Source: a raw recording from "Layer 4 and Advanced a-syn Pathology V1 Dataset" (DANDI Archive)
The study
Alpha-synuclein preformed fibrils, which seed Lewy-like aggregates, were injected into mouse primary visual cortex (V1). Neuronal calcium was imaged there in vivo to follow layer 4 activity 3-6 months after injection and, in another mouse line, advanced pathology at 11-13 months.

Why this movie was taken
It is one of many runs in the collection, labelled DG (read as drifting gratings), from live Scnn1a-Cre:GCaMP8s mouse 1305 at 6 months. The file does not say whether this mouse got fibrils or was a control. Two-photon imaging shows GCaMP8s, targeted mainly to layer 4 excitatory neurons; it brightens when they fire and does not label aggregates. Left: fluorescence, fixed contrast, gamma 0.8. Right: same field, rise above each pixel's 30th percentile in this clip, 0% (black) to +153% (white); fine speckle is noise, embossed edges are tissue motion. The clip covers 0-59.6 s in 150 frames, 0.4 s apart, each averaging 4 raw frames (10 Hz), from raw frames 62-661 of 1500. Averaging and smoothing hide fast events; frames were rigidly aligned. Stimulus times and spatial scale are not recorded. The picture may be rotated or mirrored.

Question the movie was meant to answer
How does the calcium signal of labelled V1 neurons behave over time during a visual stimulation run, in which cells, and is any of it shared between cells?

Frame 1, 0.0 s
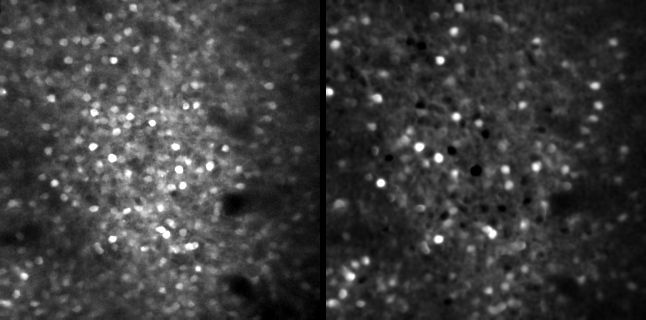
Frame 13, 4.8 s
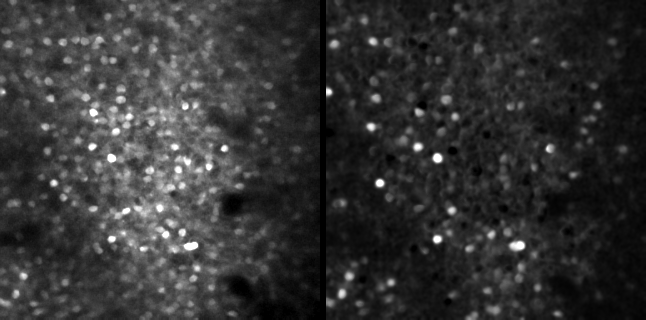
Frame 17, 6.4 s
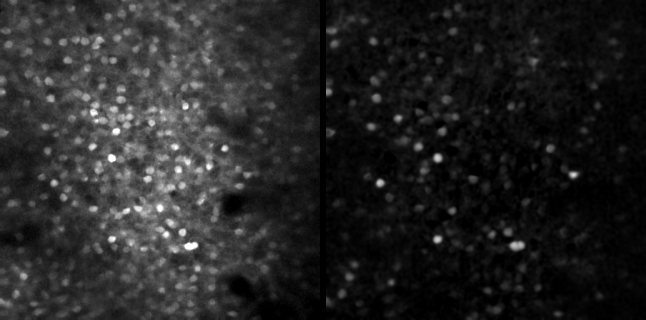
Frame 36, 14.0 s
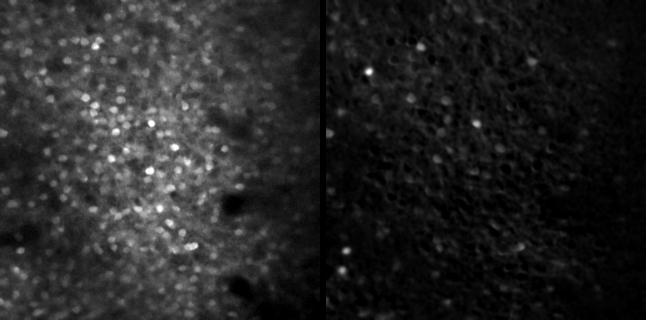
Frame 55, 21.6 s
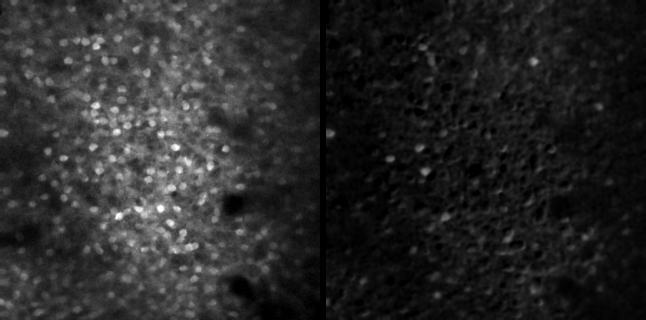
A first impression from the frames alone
The 55 s burst partly reinstates the opening ensemble. Comparing close-ups at 0-4.8 s and 55.2-57.6 s, the top two row cells are at the same positions as two of the brightest opening neurons. The lowest row cell matches a weaker opening neuron. An outlying left cell is active in both epochs, and the lower-central cell of 55-56 s coincides with one of the touching pair bright at 3.2-4.8 s. The central neuron is low in both epochs. The notes treated the late burst mostly as a new event. As inference, a specific co-active set, with one opposed cell, may recur about 50 s later. Candidate causes are a repeated grating or an intrinsic recurrent assembly. Several opening cells do not return, so the match is partial.

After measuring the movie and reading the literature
A few neurons fire together again 50 seconds later
Five mouse visual-cortex neurons that were bright together at the start of a one-minute recording brightened together again about 50 seconds later, but only 13 of the 88 neurons in the starting group did so, and without stimulus times the cause (a repeated picture, or the brain's own activity) is untested.

The decisive tests for the cause, aligning the recurrence to grating identity or behaviour and scanning all 1500 raw frames, cannot be run: stimulus times and behaviour are not stored and the clip holds 600 raw frames. What can be tested is whether the same cells return and whether that exceeds chance.

At the start of the clip the imaged V1 field is broadly active: 88 of 378 segmented cells sit more than 30% above their later level, and most fade within about 10 s. A compact burst begins between 54.4 and 55.6 s. Five of the five active neurons named by the first reader are the same somata in both epochs, with centroids within 0.8 px and low medians between.

The recurrence is partial. Thirteen of 88 opening cells rise again, and three of the five largest burst risers were weak or silent in the opening. With all cells, resemblance to the opening peaks at the burst and exceeds a scan-corrected shift null in 6 of 6 variants (p 0-0.002), but dropping the three strongest contributors removes significance (p = 0.09). Twelve of 22 burst event cells were opening-active against 31 of 129, and none of 11 other event times shows an excess. That test passes in 4 of 4 onset settings at the 0.3 cut-off, 2 of 4 at 0.2 and 0 of 4 at 0.5. The defensible claim is therefore about a handful of cells, not an ensemble-wide replay.

One part fails: the central neuron is not low in both epochs. It is display-saturated from 30 s through the burst, and looks dark on the right only because its baseline was high.

Could processing have made this? Averaging four frames and smoothing widen transients and hide firing order within 0.4 s, and 8-bit clipping flattens peaks, but none of these can place solid somata at the same positions twice; neuropil factor and amplitude capping do not change the result. The 30th-percentile display did create the false 'low' central cell. Excerpting truncates the opening, whose onset is unseen, and limits us to one recurrence. This is a single optical plane, not a projection.

A repeated or similar drive is my preferred inference (about 45%), an intrinsic or arousal-linked subset next (35%), chance overlap of excitable cells 17%. Event onsets show no significant cadence, and pattern recurrence of some kind appears in 5 of 5 other movies, one spontaneous, uncorrected for multiple tests. This ensemble was seen in none of them and could not be properly retested.

Partial recurrence of coactive groups in V1 is established in layer 2/3 (PMC8376248; PMC11015011). What remains is one more instance, in layer 4-targeted neurons, with no bearing on synuclein because the injection is unknown.

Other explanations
1. Intrinsic ensemble, or arousal/locomotion-linked subset, about 35%. For: pattern recurrence without gratings in rec_16239057 (level p <0.003, rise p 0.017 in one version but 0.122 in another); the opening is a broad raised state. Against: the subset returns without the broad state. Untested: no behaviour record.
2. Broad opening plus a few excitable cells, overlap by chance, about 17%. For: 88 cells are opening-active; dropping three or four cells removes significance; the event test fails at the >0.5 cut-off. Against: 0 of 11 other event times overlap in excess; shift nulls that keep each cell's own activity are exceeded in 6 of 6 variants.
3. Motion, focus, neuropil or processing artefact, about 3%. Against: solid somata coincide within 0.8 px; residual shifts are at most 0.55 px and unrelated to onsets (r = -0.02); same result with neuropil factor 0, 0.7 or 1.
4. Repeated or spliced frames: excluded; smallest frame difference 3.2 grey levels, and most opening cells are dark in the burst.
5. Fibril-induced hypersynchrony: cannot be assessed, injection group not stated.

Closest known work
NEAREST, PMC8376248 (opened at passages), Long-term stability of cortical ensembles. Same: V1 two-photon imaging, coactive groups recurring in spontaneous and grating-evoked activity, with partial membership ('stable' means at least 50% retained). Differs: layer 2/3, timed stimuli, many recurrences, no synuclein. Left as new here: only a single instance in layer 4-targeted neurons, with lower retention (13 of 88) than that paper's criterion, though measured differently.
PMC11015011 (opened at passages): grating ensembles with active and inactivated neurons; 47% of onsemble neurons respond at the preferred orientation. Same: partial re-recruitment. Differs: layer 2/3, many trials; the supposed opposed neuron here is not low in the second event.
PMC7092962 (opened at passages): about 90% of layer 4 neurons respond to gratings; background, no ensembles.
PMC8643497 (opened at passages): striatal fibril seeding raises activity and whisking-related pair correlations in S1 layer 2/3. Same: synuclein, two-photon. Differs: region, layer, injection site; no pattern recurrence in the passages read.
PMC11785254 (opened at passages): spiking and coherence in motor cortex after fibrils; not the source.
PMC6971207 (not opened, abstract): imaging of V1 layer 4 excitatory neurons; closest for cell type.

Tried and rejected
- First trace extraction used coordinates off by the viewer's header; redone in a check.
- Level-recurrence null in a check was invalid (circular wrap joins clip ends, null 0.98); redone with lags of 15-45 s in a check. Results that did not pass there: rec_16239188 motion-regressed level p 0.083; rec_16239057 raw rise p 0.122; rec_16239116 motion-regressed level p 0.107 and rise p 0.105. Main movie raw level only p 0.045 (this lag range excludes the opening-burst pair).
- Motion-regressed template similarity moved the peak to 52.0-52.4 s with an implausibly low null (95% point -0.03). I judged the regressors to share the slow opening trend and did not rely on it, but it did not reproduce the 55 s peak.
- All cells except the six named ROIs: burst similarity 0.08, best window 0.115 at 44.4 s, not above null (95% point 0.127); event overlap 7/17 against 25/123, p = 0.03 without scan correction. Choosing those cells is post hoc.
- Event cut-off variants: significant in 6 of 12; the peak window starts at 53.2-53.6 s and so spans the 54.4-55.2 s onsets, except one variant at 39.2 s. A window centred on 55.2 s alone is below 0.05 in 3 of 12.
- Stimulus cadence: none in the main movie (p 0.12); nominal peaks in two others (3.07 s, p 0.047; and 2.02 s, p 0.037 in the spontaneous run), so not used.
- Three-month field: affine fit r = 0.73 locates the touching pair but not the upper two row cells; depth may differ, so this is not evidence of absence.

